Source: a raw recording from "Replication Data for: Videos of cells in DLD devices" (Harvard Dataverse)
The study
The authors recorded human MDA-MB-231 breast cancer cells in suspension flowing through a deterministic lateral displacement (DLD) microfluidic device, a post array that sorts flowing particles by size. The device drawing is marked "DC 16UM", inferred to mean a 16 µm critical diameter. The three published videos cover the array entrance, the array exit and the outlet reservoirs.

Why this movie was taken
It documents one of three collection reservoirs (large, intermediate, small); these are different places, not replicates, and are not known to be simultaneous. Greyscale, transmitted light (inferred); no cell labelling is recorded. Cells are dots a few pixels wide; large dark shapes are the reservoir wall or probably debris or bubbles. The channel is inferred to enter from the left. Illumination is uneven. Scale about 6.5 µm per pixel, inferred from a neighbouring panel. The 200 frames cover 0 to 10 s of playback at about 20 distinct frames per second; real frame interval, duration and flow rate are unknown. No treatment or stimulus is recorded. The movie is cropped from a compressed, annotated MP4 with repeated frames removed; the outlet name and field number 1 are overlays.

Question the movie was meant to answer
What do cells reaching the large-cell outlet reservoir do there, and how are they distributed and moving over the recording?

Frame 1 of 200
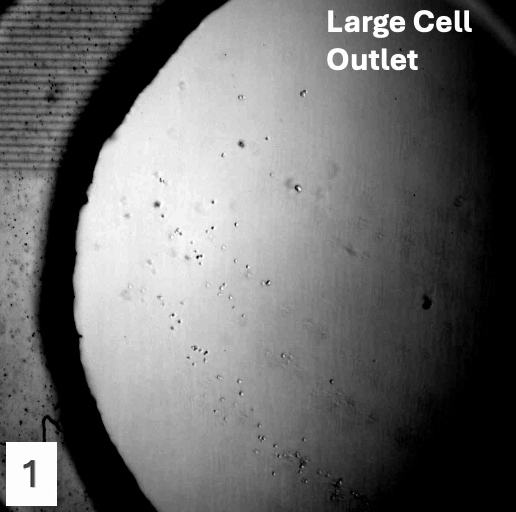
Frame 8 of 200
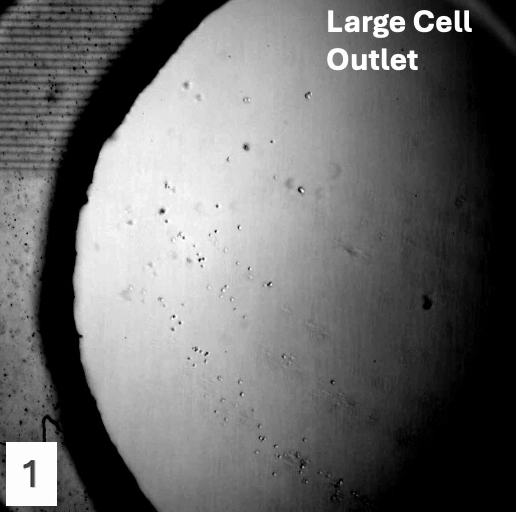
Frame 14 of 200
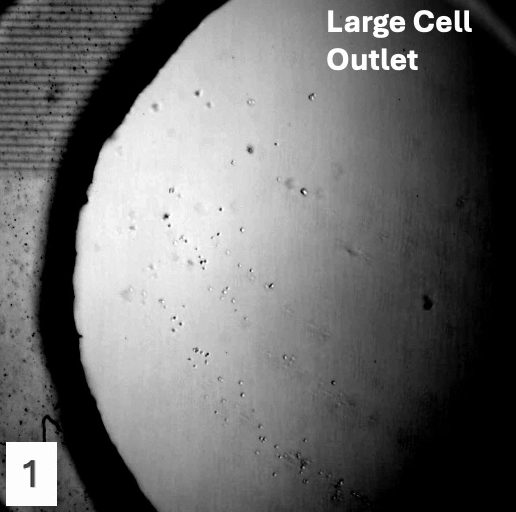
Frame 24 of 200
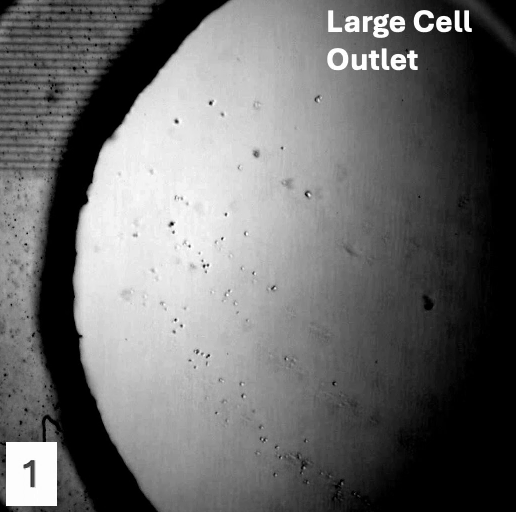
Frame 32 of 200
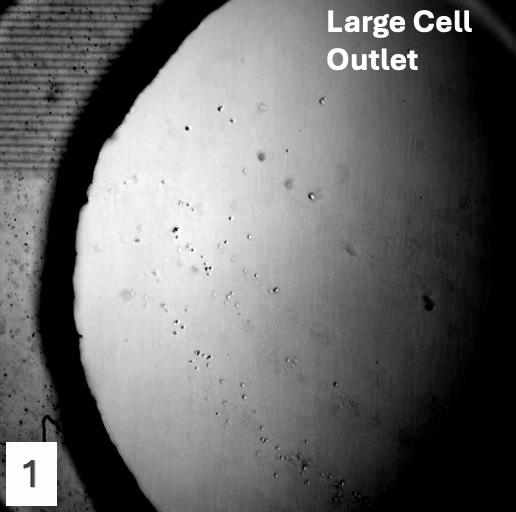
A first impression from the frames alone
Neighbouring large and small bodies leave focus at very different rates, as size-dependent sinking would produce. Seen: a large and a small body start close together and both fairly sharp. The large one is clearly diffuse by about frames 23-60, while the small one stays compact until roughly frame 110. Their horizontal travel to frame 81 looks nearly equal. In the upper trio, the larger members also turn into broad pale rings while smaller companions stay sharp. A still smaller speck deeper in comes into focus only very gradually over the whole movie. Established: Stokes settling speed rises with the square of diameter, whereas vertical flow carries neighbours of any size together. Inference: this favours gravity (or buoyancy) over vertical flow, which the notes left open. If so, the reservoir continues a second, vertical size separation after the array. Cautions: starting heights are unknown, and a large object's blur is easier to notice.

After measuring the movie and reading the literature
Time in focus follows position, not clearly size
One large body does blur sooner than a small neighbour, but among 48 bodies in this reservoir the larger of two neighbours blurred first in only 40 of 95 pairs, while position mattered strongly, so this movie gives no evidence that bigger cells sink faster.

Do large cells arriving in the large-cell reservoir sink faster than small ones, so that gravity sorts them again after the post array? The decisive test, vertical speed against diameter with a calibrated height scale and density-matched medium, cannot be run on this movie. What can be tested is how long bodies of different size stay in focus.

The first reader's examples are real. The large dark body and the small one ahead of it travel equally far to frame 81, but sharpness halves in 66 and 108 frames. Three large bodies of the upper group fade in 40-46 frames and one smaller companion takes 95, though that companion also drifts more slowly.

They do not make a rule here. A small body beside the large dark one fades sooner than it does, and three other large bodies stay sharp for 100 frames or more. In the upper stream, 7 of 9 small bodies fade within 33 frames, like most large ones. Among 48 bodies, the larger of two neighbours left focus first in 40 of 95 pairs, as in shuffled data, and in 21 of 48 pairs matched for speed. With place and speed held fixed, larger bodies stayed sharp somewhat longer. A moderate size effect added to shuffled data would have given 79%.

Evidence the other way comes from the other outlets. In the intermediate reservoir, one size measure shows no effect (95 of 198 pairs), but another does (122 of 189). In the small-cell reservoir larger bodies lost focus sooner (n=23, 14 never lost it), but large and fast bodies lie together near the inlet edge. Weak settling is therefore not excluded, particularly since large bodies tolerate more blur.

Position is the consistent predictor: y against time in focus, 0.72 in the main movie and 0.54 in the intermediate, and 0.37 and 0.31 after allowing for speed. Drift speed correlates strongly on its own, but not once position is allowed for, so it is not shown to act separately.

The large dark body is also a poor test case. Ordinary cells go from dark to bright-centred to pale ring; this one stays dark and spreads with nearly constant total darkness. It may be debris, a clump, or on the other side of focus.

The best explanation is that the entering stream carries bodies of all sizes through focus at place-dependent rates. The place dependence is seen; flow as its cause, and its direction, are inferred. The record mentions only accumulation, and its paper was not found. The nearest opened paper separates oocytes by sinking in flow. Nothing new is established.

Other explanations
1. Size-dependent sinking dominates: for, D/S and T1/T2/U against T3, the absolute-signal result in the intermediate movie (122 of 189) and the small-outlet correlation. Against, q, R, L, V, 40 of 95 pairs here, and the opposite sign here once place and speed are fixed. About 7%.
2. Weak settling mixed with flow: not excluded in any movie. About 30%; overlaps with rivals 3 and 4, which concern only the named pair.
3. Different starting heights and selection: D is sharpest in frame 1, so its focus history is unknown. Enough to account for the pair.
4. D is optically unlike the cells: total darkness nearly constant (net -21 at frame 1, -22 at 104) and it spreads into a dark patch, whereas S, T1, T2, U and P go dark -> bright centre -> pale ring. It may be an opaque clump or debris, or lie on the other side of focus (opposite vertical direction). About 70% that it is not comparable with ordinary cells.
5. Compression, projection or excerpting: no projection or averaging was made. The crop and compressed 8-bit MP4 soften faint small bodies and may shift sharpness scores, and removed repeats leave real time unknown, but both members of a pair share these. Background median subtraction could dim slow bodies. They cannot make D/S by themselves (about 3%).

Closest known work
Nearest opened: PMC6155318 (opened, passages): bovine oocytes injected in the upper half of a 1 mm high channel flow while sinking and are separated by sedimentation rate. Same: gravity separation of cells in flow. Differs: designed device, sucrose buffer, sorts by oocyte quality, not diameter. 
PMC6273264 (opened, passages): simulated cell sedimentation at vertical and parallel chip inlets; faster flow can reduce it. Differs: inlet, simulation, no DLD.
PMC9246883 (not opened, abstract): brightfield defocus with a reference library maps flow in 3D. Same: defocus as height. Differs: calibrated seed particles, no DLD cells.
PMC5382175 (not opened, abstract): microparticle sedimentation velocity by flow imaging to obtain density and porosity.
Left as new: nothing established. A size-dependent second sorting in a DLD reservoir would be, but is not supported here.

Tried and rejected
My earlier claim that drift speed sets focus loss was withdrawn: it vanishes once position is allowed for (-0.02 main, -0.09 intermediate) and among local pairs (31 of 72, 77 of 168). Detection-only tracks broke when bodies blurred; replaced by seeded trackers. Late T2 and q (after about frame 110) were contaminated and not used. Rms width was rejected as size because small bodies are resolution-limited. Absolute signal is reported beside net extinction: it is highest for sharply focused bodies, whose threshold crossing is earlier by construction, so I trust it less, but that was not tested. The first positive control was weak, injecting onto unshuffled data; in the intermediate interior-peak subset (n=47) it reached only 0.50 and 0.63. It was replaced by a shuffled one. Interior-peak subsets alone: larger faster 0.42 of 40 (main), 0.34 of 109 (intermediate).

